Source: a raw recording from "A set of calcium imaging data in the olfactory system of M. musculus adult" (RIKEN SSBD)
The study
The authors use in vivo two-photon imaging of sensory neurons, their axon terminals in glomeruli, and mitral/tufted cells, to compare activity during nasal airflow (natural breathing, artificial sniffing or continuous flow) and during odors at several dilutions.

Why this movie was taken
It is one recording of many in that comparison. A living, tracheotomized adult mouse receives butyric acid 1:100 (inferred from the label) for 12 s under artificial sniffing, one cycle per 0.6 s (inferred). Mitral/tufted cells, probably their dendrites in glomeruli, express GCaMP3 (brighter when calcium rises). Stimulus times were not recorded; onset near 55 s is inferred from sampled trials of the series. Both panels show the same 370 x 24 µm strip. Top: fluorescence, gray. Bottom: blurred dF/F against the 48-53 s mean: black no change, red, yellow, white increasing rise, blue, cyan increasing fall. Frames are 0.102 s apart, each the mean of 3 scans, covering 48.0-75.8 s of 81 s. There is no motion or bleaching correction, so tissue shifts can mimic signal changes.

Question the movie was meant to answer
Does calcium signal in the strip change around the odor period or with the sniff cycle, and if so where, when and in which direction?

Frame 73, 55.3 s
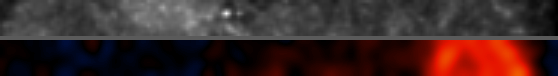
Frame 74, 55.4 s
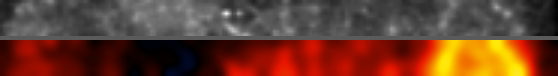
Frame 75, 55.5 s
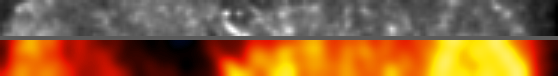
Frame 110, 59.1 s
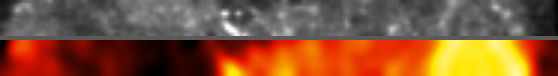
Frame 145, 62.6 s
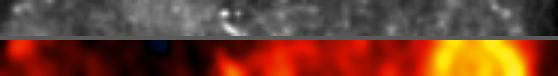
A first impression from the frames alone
One glomerulus-sized patch leads its neighbours by about 0.1 s on all twenty odor sniffs, in both rise and fall. Frames and notes: the hot patch rises at 55.3 s, one frame before the rest, and the order repeats each sniff. At 66.8 s it gains calcium while the other regions are still losing it. It also starts to fall first. A lead in both directions is a shift in sniff phase, which a larger amplitude crossing threshold earlier would not fully explain. Known: glomeruli can differ in latency within a sniff. Inference: this could be a stable phase code, a receptor-sensitivity effect or delayed lateral excitation. Adaptation lowers the crests without obviously removing the lead, so the timing may be partly independent of response strength.

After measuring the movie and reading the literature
One patch's signal peaks early every odor sniff
In one spot of one mouse's smell-processing tissue, the calcium signal of one patch peaked and bottomed about a tenth of a second before the central tissue beside it on every odor sniff of four recordings, but part of that lead may come from how the calcium indicator behaves in a strong response.

What could not be tested comes first: there is no dilution series, sniff trace, sensory-terminal imaging or circuit block, so the cause of the lead and its independence from response strength stay open. All counts are from one patch in one field.

Under a clockwork artificial sniff (0.601 s), butyric acid drives several territories in this strip of olfactory bulb, and the patch near the dim end runs ahead. It starts one frame before the rest on the first odor sniff. Against central neuropil it leads on 80 of 80 crests and 76 of 76 troughs in four trials, by roughly 90-107 ms; against the far end by about 80 ms. The phase profile is stepped, as expected of separate glomeruli, though that the patch is one glomerulus is inferred.

Averaging, blur and scan order do not explain this: the analysis recovers a true 100 ms delay as 102 ms, and the same pixels are within 17 ms of central before odor and 14 ms after. A larger response crossing threshold sooner cannot shift crests and troughs.

Indicator behaviour is the serious rival. When simulations are matched to the measured sizes and modulation depths, saturation and faster binding alone give a steady lead of 34-80 ms, short of the measured 98-105 ms but a large part of it. The end of odor speaks both ways. The start of the final fall leads central by 51-94 ms in all four trials, where matched simulations give 11 ms at most. Yet at half height the lead is only 5-16 ms, and the patch is later than the far end, unlike a pure shift. A real latency difference plus indicator stretching fits best.

The lead grows slightly as responses adapt (88, 102, 107 ms). This goes against shrinkage in proportion to amplitude, but simulations allow either direction and the neighbours adapt more, so it does not show a strength-independent code.

With the clock checked across air-only periods, the patch advances by 76-107 ms at odor, central moves 8-22 ms later and the far end 11-23 ms earlier. This does not favour delayed neighbours, but the small pre-odor rhythm contains tissue motion and perhaps shared signal.

The kind of result is established. The nearest paper opened, PMC8059884, shows glomerular latency differences consistent across inhalations; PMC6397951 and PMC6597857 agree. The likely source, Iwata et al. 2017, is known here only from reference lists. What is left is a quantified four-trial example with a large apparent step between neighbours.

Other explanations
1. Indicator saturation and faster effective binding at high calcium, alone. About 15%. My first simulation gave 50 ms at most but did not match the measured ratio of modulation to mean. Wider searches reached 113 ms unrestricted, 75 ms when matched and 80 ms in a further matched set. Against it alone: measured 98-105 ms, and the early start of the final fall. The model has no adaptation and its parameters are assumed.

2. Scan-line timing. One strip scan takes about 36 ms, and the same pixels show no such lead outside odor. Less than 2%.

3. Threshold effect of a larger response. It cannot by itself shift crests and troughs. Excluded as the sole cause.

4. Motion. Sniff-locked x displacement exists (about 0.1-0.2 display pixel, SNR 4-6 in most windows), but it should also act before and after odor. About 1% as the cause.

5. Stronger drive or higher sensitivity giving a shorter latency: a version of the best explanation, not excluded.

6. Neighbours delayed by lateral circuits. Central is 8-22 ms later in odor than before, hot 76-107 ms earlier, far 11-23 ms earlier. Not favoured, about 5%; the pre-odor reference is impure.

7. Tufted- versus mitral-dominated signal: untestable here, overlaps the best explanation.

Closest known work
Nearest, PMC8059884 (opened at passages). Same: glomeruli in one field respond to one odor at different latencies, seen in single trials and consistent across repeated inhalations, with nearly sinusoidal waveforms in awake mice. Peak latencies span 187 ms overall; the range within a field for one odor has a median of 27 ms. Differs: glutamate sensor, many odors, natural sniffing in that part. What is left as new is only this example: four trials under a fixed 0.6 s artificial sniff, with an apparent lead large beside that median (but this patch was picked for being earliest, and the lead may be inflated by the indicator).

PMC6397951 (opened at passages). Same: glomerulus-specific onset latency, about 150 ms spread overall, tens of ms within one. Differs: juxtaglomerular cells, onset only.

PMC6597857 (opened at passages). Same: artificial inhalation, two-photon, diverse M/T latencies and glomerulus- and odor-specific sensory latencies. Differs: 0.25 Hz, GCaMP6f, little clean-air response.

PMC7378796 (opened at passages). Sniff-locked OSN and M/T calcium; odor-evoked phase advance in putative mitral cells. Differs: not neighbouring glomeruli under a fixed clock.

PMC4672005 (opened at passages). Adapted M/T responses resemble lower-concentration responses. Differs: awake mice, not glomerular calcium.

Iwata et al. 2017: cited in these, not opened.

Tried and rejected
- Duplicates, saturated pixels: none of consequence.
- Projection, averaging, excerpting: gamma was inverted; 3-scan averaging keeps a true delay (simulated 100 ms returned 102, identical traces 0). Blur would mix neighbours and reduce the step. The 48-75.8 s excerpt includes pre, odor and post. None explains the lead.
- Withdrawn after checking: that neighbours stay within 10 ms of their airflow phase. With the clock set to match pre and post, central is +9 to +19, x 335-425 +7 to +20, far -8 to -22, bright +6 to +59, edge +28 to +56 ms. So several regions move, hot by far the most forward.
- Withdrawn: that indicator kinetics give only 10-30 ms.
- Withdrawn: that equal or slower decay in hot argues against kinetics; slow late decay is what saturation predicts.
- Lead versus hot sine amplitude: rho -0.36, -0.63, -0.37, -0.66; two of four significant, confounded with time.
- Pre-odor rhythm also appears in the bright dot and the edge outside the patch, and with x motion.
- 10% onset crossings: noise-dominated. File 12 is not on the list.

